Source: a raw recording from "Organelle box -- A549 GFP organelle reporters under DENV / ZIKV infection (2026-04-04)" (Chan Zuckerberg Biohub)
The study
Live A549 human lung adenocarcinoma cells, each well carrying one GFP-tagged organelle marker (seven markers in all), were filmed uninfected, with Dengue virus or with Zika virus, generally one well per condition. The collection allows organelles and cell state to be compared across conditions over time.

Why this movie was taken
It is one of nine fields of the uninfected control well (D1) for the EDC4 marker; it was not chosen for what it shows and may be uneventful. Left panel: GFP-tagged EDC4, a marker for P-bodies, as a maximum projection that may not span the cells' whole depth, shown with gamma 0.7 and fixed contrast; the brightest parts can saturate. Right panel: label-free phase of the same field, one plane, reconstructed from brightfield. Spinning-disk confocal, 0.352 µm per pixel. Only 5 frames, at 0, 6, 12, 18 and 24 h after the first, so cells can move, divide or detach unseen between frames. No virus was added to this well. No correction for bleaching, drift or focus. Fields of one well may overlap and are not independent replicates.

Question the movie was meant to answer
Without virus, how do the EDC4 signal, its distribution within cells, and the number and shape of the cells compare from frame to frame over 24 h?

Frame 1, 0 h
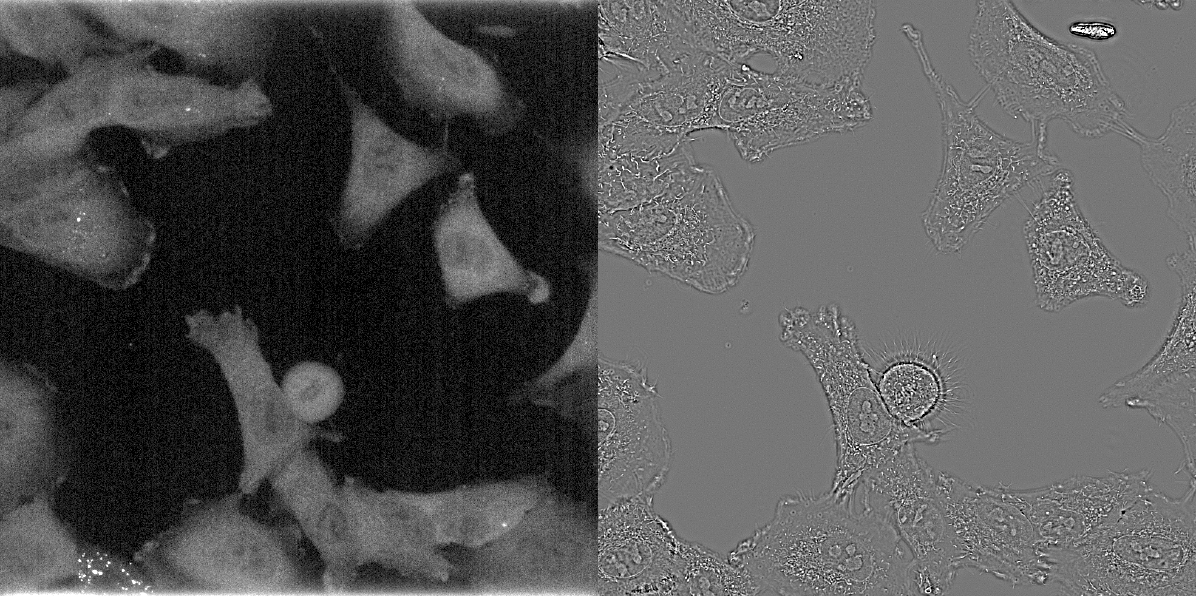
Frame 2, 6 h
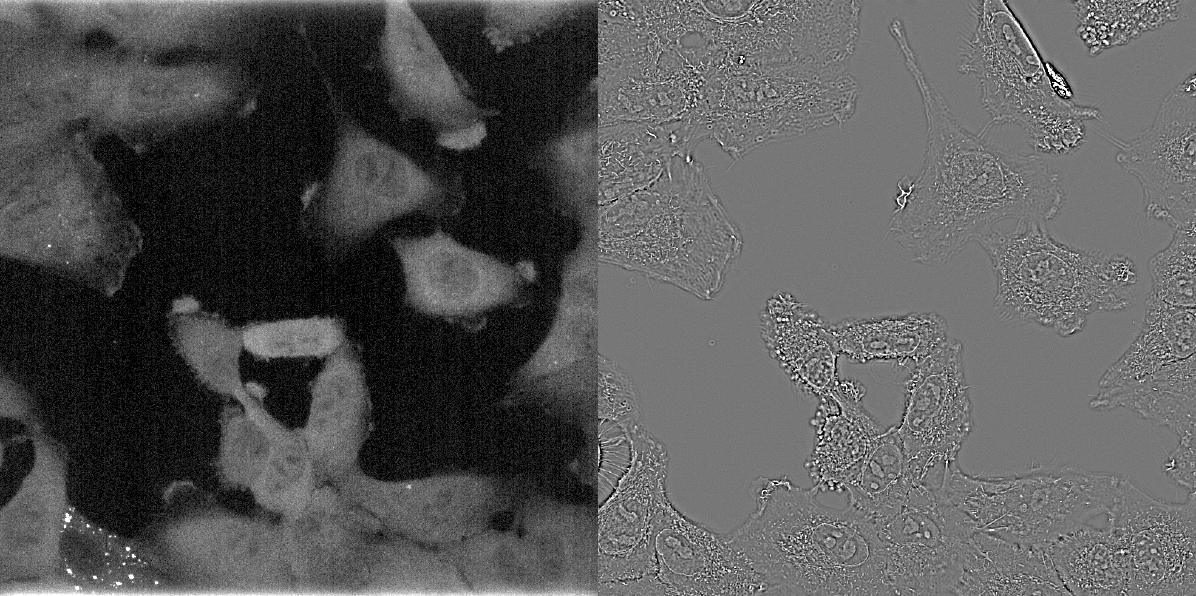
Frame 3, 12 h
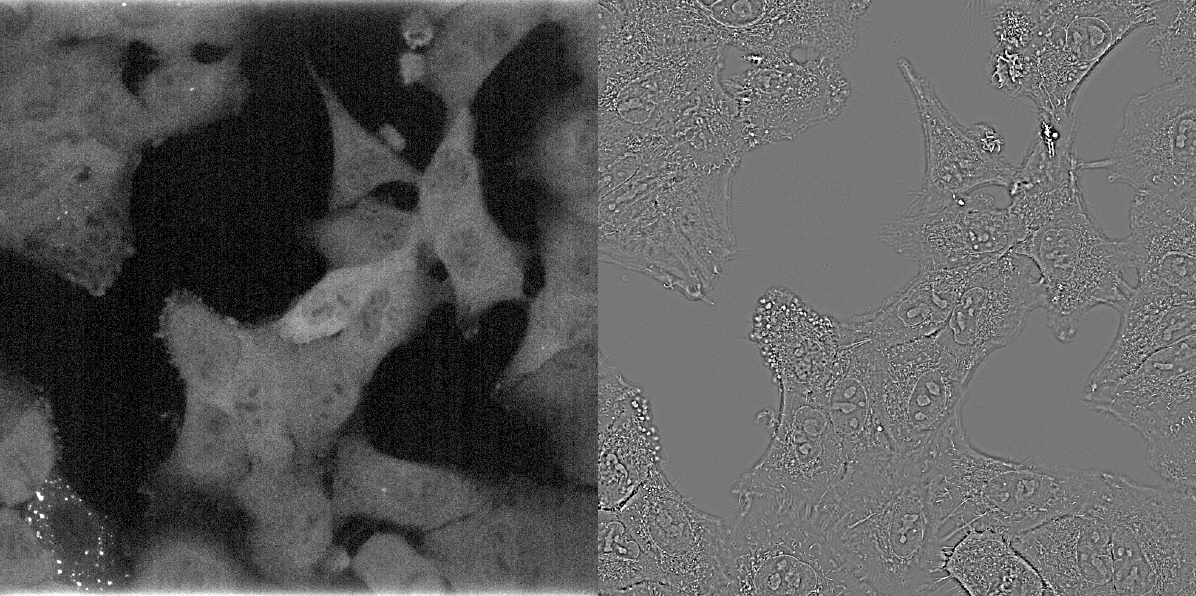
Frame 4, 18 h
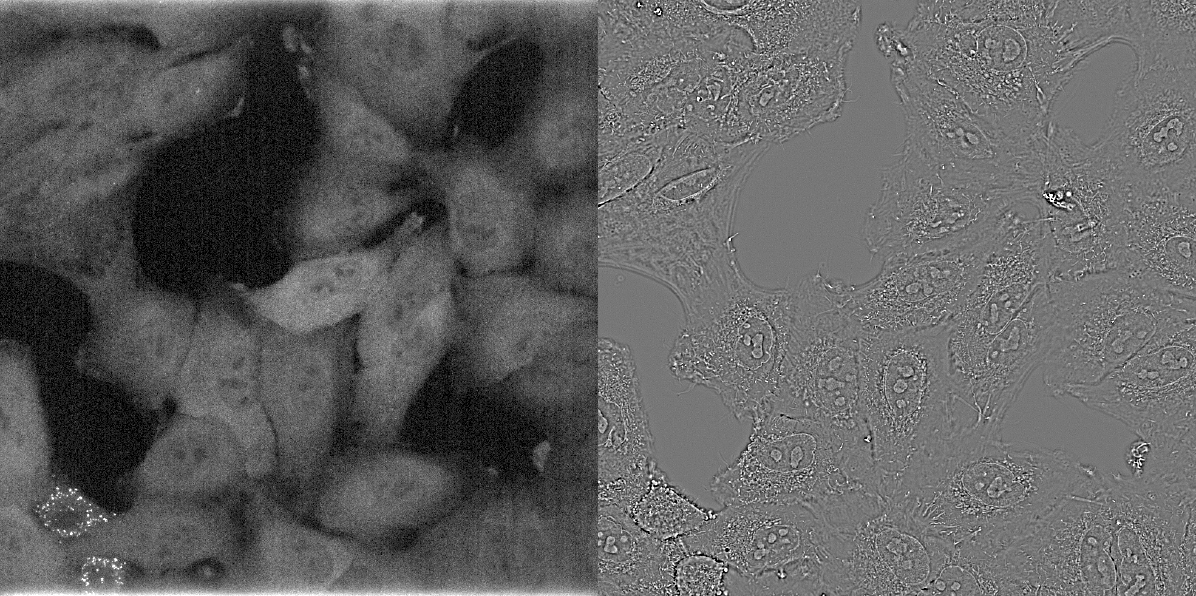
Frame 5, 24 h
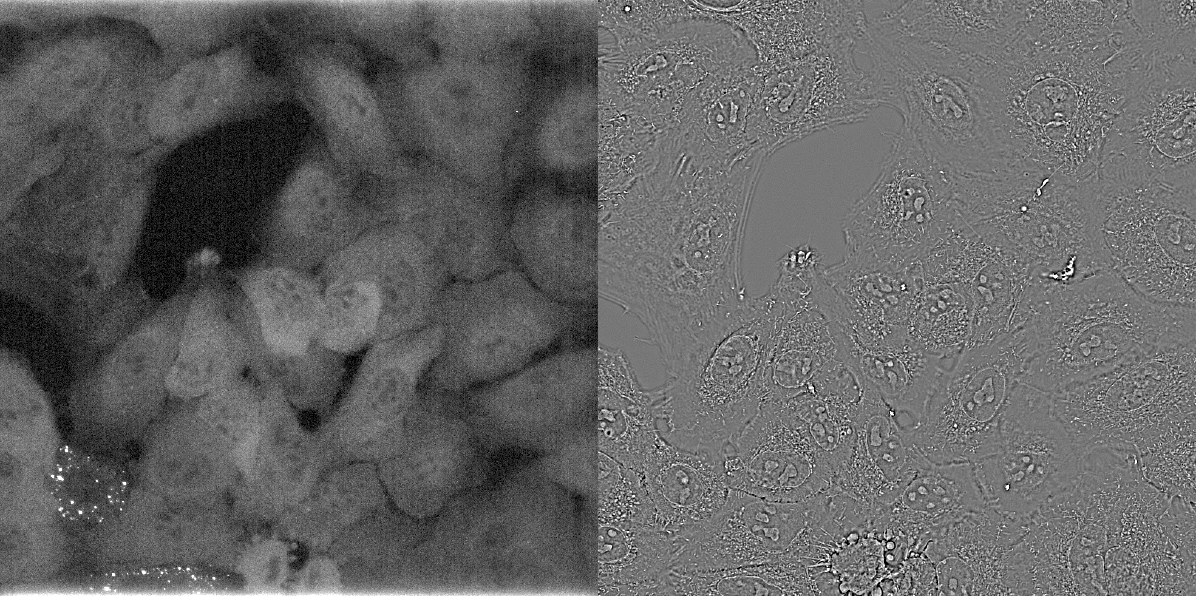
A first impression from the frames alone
A rare cell with many EDC4 foci and a depleted diffuse and nuclear pool, stable for 24 h. Frames: this cell holds many bright foci around a dark nucleus in every frame, while touching neighbours stay diffuse. Its nuclear signal is about half that of its neighbours (earlier notes). Foci and diffuse pool therefore differ together, and the state outlasts crowding. Inference: it may express intact reporter at a level that condenses, carry a stable shift in mRNA-decay state, or hold more translationally repressed mRNA. A less obvious reading is that this cell shows the correct EDC4 localisation and the diffuse majority is the abnormal population. The foci could also be aggregates or autofluorescent lysosomes, since no second marker was used. If such cells recur, their frequency could confound infected versus uninfected comparisons.

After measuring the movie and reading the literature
Rare spotty EDC4 cells, apparently inherited through division
In an uninfected well, two cells followed for a day kept dozens of bright dots of a P-body marker and a weaker glow elsewhere, and each seems to have given two dotted daughters, which suggests a lasting difference in the reporter though its cause was not tested.

What was not tested comes first. The reporter's construct is undisclosed, and there was no genotype, blot, second P-body marker, empty channel or filmed mitosis. The cause of the phenotype is therefore inference.

What is seen: EDC4 scaffolds the decapping complex in P-bodies, so a tagged line should show cytoplasmic dots, yet most cells here glow through cytoplasm and nucleus. One lower-left cell carries 29-57 dots in frames 1-3, against 4-8 near-threshold hits in neighbouring boxes. Its measurable nuclei in frames 2-5 have 0.36-0.60 of neighbouring signal. The reader's description is right for that cell.

The boldest claim kept is small. Two of two cells that could be followed stayed dotted, and after apparent division four of four daughters were dotted. In the main movie one spread cell at 12 h is replaced at 18 h by two compact ones; in uninfected_3 one nucleus at 18 h becomes two with a new boundary at 24 h. The main pair is weaker evidence, since the lower cell touches the edge and may have come in from outside. The fields did not overlap by a test that recovered a known overlap, but both are from one well.

Several measurements go against a clean story. Only three of four daughters have a dim nucleus; the lower 18 h cell matches its row. New dot clusters do appear late in the DENV_6 and ZIKV_6 fields, although not inside the four uninfected fields, so dots alone do not mark a lineage. Foci hold 11-17% of projected signal; diffuse plus foci falls well short of a neighbour in uninfected_3 but nearly balances in the main movie. Dots are more numerous than the 7±3 reported for U2OS. Maximum projection and clipping could bias these totals, though they could not produce dots in one cell and not its neighbour.

The best explanation, at about 60%, is a mosaic reporter line: a minority lineage whose EDC4 fusion localises, among cells with a diffuse GFP species. Mixed expression and aberrant integration are known in tagged populations. Over-condensation in a subclone, autofluorescence, contamination and a lasting mRNA-decay state remain possible. The last would be novel; I give it 6%.

The nearest opened paper (PMC3534667) shows GFP-Dcp1a P-bodies dissolving at mitosis and daughters not remembering their number. What is new is only this persistent split in one EDC4 line. Neither the record nor the searches (19, 32) report it.

The practical message is quality control: if the majority signal is not localised EDC4, field averages may say little about P-bodies. Sorting both classes, blotting for GFP and staining DCP1A or DDX6 would decide.

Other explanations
1. Over-condensed or aggregated EDC4 in cells expressing more or another form of the fusion, about 18%. For: 29-70 foci in cells counted singly before division, against 7±3 Hedls-marked P-bodies in S/G2 U2OS cells. Against: lower diffuse signal. It overlaps with the mosaic explanation.
2. A lasting shift in mRNA decay or translational repression with the same reporter in all cells, about 8%. For: persistence; foci and diffuse pool differ together in most readings; near balance in the main movie. Against: P-bodies are reset at mitosis without memory of number in Dcp1a cells. Foci-free dim cells in DENV_6 suggest the two features can separate, but whether those cells divided was not established.
3. Autofluorescent lysosomes or debris, about 8%. For: no empty-channel control, and late foci in infected wells, some in dying-looking cells. Against: both tracked cells look healthy, appear to divide, and show no obvious matching phase granules by eye.
4. A contaminating cell of another reporter line, about 5%; not testable here.
5. Imaging artefact, about 1%: the U3 cell is away from the edges and its neighbours in the same frame differ.

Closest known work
NEAREST: PMC3534667 (opened at matched passages). Same: GFP-tagged P-bodies followed live through division. Different: Dcp1a in U2OS; P-bodies vanish before mitosis and reform with no memory of number. The passages read describe no dotted-versus-diffuse split. LEFT AS NEW: a many-foci, low-diffuse phenotype in 2 tracked cells of one EDC4 line that persists and is seen as foci in 4 of 4 apparent daughters. The likely cause (mosaic tagging) is of a known kind.
PMC9987799 (opened at matched passages). EDC4 foci formation and domains in transfected HEp-2 cells; no mosaic stable line in the passages read.
PMC11037917 (opened at matched passages). Random lentiviral integration of a split-tag fragment gives heterogeneous, silencing-prone populations; iPSCs, not EDC4. The tag type here is unknown.
PMC11098740 (opened at matched passages). A small share of tagged clones may carry additional or aberrant integrations; no EDC4 passage found.
PMC13586276, PMC3995692 (not opened; abstracts only). EDC4/Ge-1 in P-bodies.

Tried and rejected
Foci as an edge-band artefact: rejected, because the U3 cell is away from the edges.
Duplicate cell through field overlap: none found.
Rescuing the lower 18 h daughter by same-row comparison: failed, it is not dimmer than its row.
Low-threshold cluster counts as a frequency: rejected, because they gave clusters in every field; the strict threshold was used instead.
Mitotic dissolution as a P-body test: not possible, both divisions fall between frames. After division the 90th-percentile focus contrast fell from 0.69 to 0.53-0.54 (main) and from 0.64 to 0.53 (U3), and U3 foci rose from 70 to 94. This fits reassembly, partitioning or rounding equally.
Frequency per cell, and infected versus uninfected: not measured, no reliable cell denominator and one well per condition.
PROJECTION AND PROCESSING: maximum projection, gamma, clipping and size reduction cannot create dots in one cell and not its neighbours. They can bias focus brightness, foci share, signal balance and the nuclear level of thick rounded cells, and can place spots above or below a nucleus onto it. The 6 h excerpting leaves division inferred.

